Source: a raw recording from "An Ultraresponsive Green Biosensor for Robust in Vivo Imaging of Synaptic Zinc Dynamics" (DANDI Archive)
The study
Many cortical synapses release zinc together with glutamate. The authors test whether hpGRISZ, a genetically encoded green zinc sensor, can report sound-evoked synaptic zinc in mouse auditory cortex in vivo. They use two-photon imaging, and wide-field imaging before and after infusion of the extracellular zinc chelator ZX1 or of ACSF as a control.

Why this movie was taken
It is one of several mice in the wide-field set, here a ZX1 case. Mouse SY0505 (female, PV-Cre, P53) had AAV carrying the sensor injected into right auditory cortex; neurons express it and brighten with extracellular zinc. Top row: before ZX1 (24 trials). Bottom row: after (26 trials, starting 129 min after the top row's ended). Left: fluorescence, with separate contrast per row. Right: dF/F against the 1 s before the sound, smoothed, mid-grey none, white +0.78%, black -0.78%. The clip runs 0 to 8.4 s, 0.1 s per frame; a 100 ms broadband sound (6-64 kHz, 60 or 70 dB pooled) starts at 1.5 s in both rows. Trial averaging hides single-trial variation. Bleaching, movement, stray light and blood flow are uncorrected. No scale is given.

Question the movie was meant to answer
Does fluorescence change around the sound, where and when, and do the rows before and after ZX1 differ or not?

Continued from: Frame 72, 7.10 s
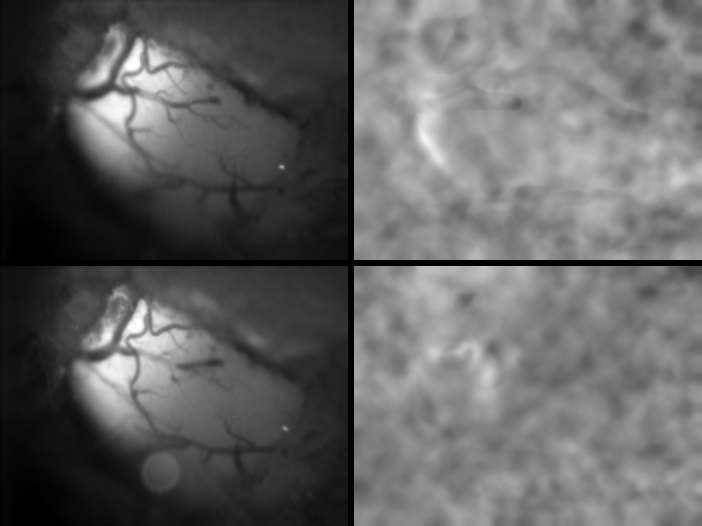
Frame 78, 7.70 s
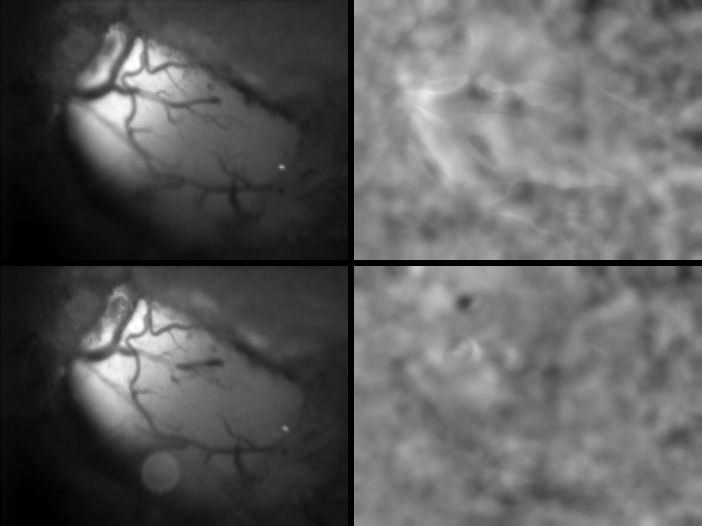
Before ZX1, the auditory cortex shows no focal zinc response 6.2 s after onset, although its tissue keeps shifting. The faint paling that had built up by 7.1 s stays near 0.2% to 7.4 s, then declines to under 0.1% by 7.7 s. It persists at 7.3 s when the marginal crescent is almost gone, which separates it from displacement; because nearby tissue shares much of it, a passing fall in blood absorption or a baseline fluctuation is as plausible as any activity. The crescent itself is strong at 7.2 s, back by 7.4 s, then breaks into softer streaks by 7.7 s as a dark patch beside the descending vessel and fine vessel outlines appear. Breathing or body movement could produce such rapid changes.

After ZX1, the paling over the descending vessel continues to fade, from about 0.3% to under 0.2%, so the weakening at 7.1 s has lasted and fits recovering blood volume or a return of focus. The upper vessel junction pales slightly up to 7.4 s and then dims too, leaving a diffuse patch by 7.7 s. The nearby dark spot becomes darker and more compact by 7.7 s, which a local vascular change or slight refocusing could cause. No broad cortical response accompanies it.

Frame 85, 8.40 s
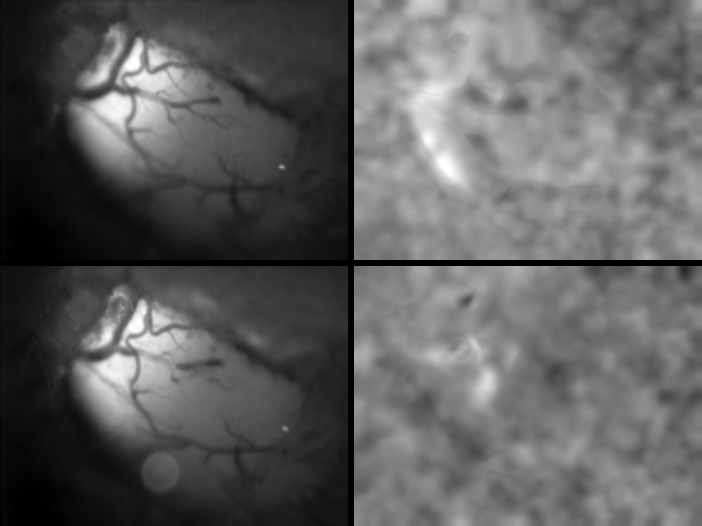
Before ZX1, the auditory cortex ends the clip without a second zinc response, 6.9 s after sound onset; faint central patches at 8.0 s do not last, and only a weak general paling of about 0.1% accompanies the final frames. The tissue keeps shifting: the marginal crescent is strong at 7.8 to 7.9 s, weaker at 8.0 s and near the limit again at 8.4 s, with no central patch. On average it has brightened for several seconds, so a slow shift underlies the flicker.

After ZX1, a dark outer margin fluctuates and remains faintly visible at 8.4 s, so movement has not disappeared after infusion. The diffuse paling of 7.7 s gathers again into a compact patch on the descending vessel. Locally reduced blood absorption or refocusing fits better than zinc release.

Overall, the sound evoked a broad brightening, roughly 2 s long, before ZX1 and a smaller, shorter one after it, a little over half as strong in the core and with the same onset. This fits partial chelation of synaptic zinc, but one mouse without its ACSF control cannot exclude reduced cortical responsiveness, movement or haemodynamic differences.

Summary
Neurons in the mouse auditory cortex express hpGRISZ, which brightens when extracellular zinc rises. From other work, many glutamatergic terminals, intracortical and some thalamic [PMC10256168], load zinc through ZnT3 and release it when active. Before ZX1, the cortex was quiet until the sound at 1.5 s. A broad central area around the lower vessel began brightening at about 1.7 s, peaked near 0.56% on average at 2.2 s, stayed above half of that until 3.3 s and was gone by 4.2 s. Synaptic zinc release followed by clearance and sensor unbinding probably explains much of this, though flavoprotein autofluorescence could contribute. The tissue around the large upper vessel darkened from about 2.3 s, most at 2.8 to 2.9 s, and recovered by about 4 s, probably as blood volume rose. The bright outer margin changed at sound onset and kept flickering to 8.4 s, mostly from tissue displacement. After ZX1, the cortex still brightened from 1.7 s, but only to about 0.31%, and fell to about 0.1% by 3.0 s. A separate vessel-linked paling appeared later and lasted to the end.

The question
The movie answers partly. Fluorescence does change around the sound: in both rows the central cortex brightens from 1.7 s, clearly by 1.9 s. The rows differ in size and duration. From 1.8 to 2.6 s the core averages 0.47% before and 0.27% after ZX1, a fall of about 40%, while below the lower vessel it is nearly the same (0.28% and 0.25%). It stays above half its peak until 3.3 s before and 2.8 s after, and by 3.7 s the rows hardly differ. At 5.5 and 7.9 s the margin brightens without the central patch, so displacement of that kind does not by itself make the response. The reduction fits partial chelation, but this mouse has no ACSF control, and its rows are over two hours apart. In recordings from other mice of the set, the response fell by about two-thirds in two given ZX1 and by about a fifth in the one ACSF mouse with a clean response, so some of the fall may be time or infusion. ZX1 itself lowers loud-sound responses of principal neurons while raising those of the pooled population [PMC5876454], and state, movement or blood flow could also contribute.

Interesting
1. The cortical response outlasts a 100 ms sound by about 2 s. Prolonged firing, slow zinc clearance or slow sensor unbinding could explain this. Timing alone does not identify zinc: flavoprotein signals in mouse auditory cortex also start 0.2 to 0.3 s after sound onset and peak near 0.6 s, with haemodynamic responses following at about 1.2 s [PMC3714279], close to the rise and vessel darkening here. The duration is clear; its cause is not. Simultaneous calcium or glutamate imaging, sensor off-rate measurements, a zinc-insensitive fluorophore and ZnT3-knockout mice would separate them.

2. The marginal band appears at sound onset, before the central response is evident, and a weaker trace of it survives after ZX1. The sound may trigger a twitch or startle that moves the brain; in other mice, sounds evoke startle-like movements within 50 ms [PMC9905016]. I am moderately confident in displacement, less so in startle. Face and body video, image registration and a zinc-insensitive fluorophore would test it.

3. After ZX1, paling grows seconds after the sound, first around the upper vessel junction (strongest near 5.0 s) and then along the descending vessel (near 6.4 s), and remains as a compact patch at 8.4 s. It could reflect reduced local blood volume or refocusing. I have low confidence in either, and nothing shows that ZX1 caused it. Reflectance imaging at haemoglobin wavelengths, vessel-diameter measurements and silent trials, with ACSF controls, would help.

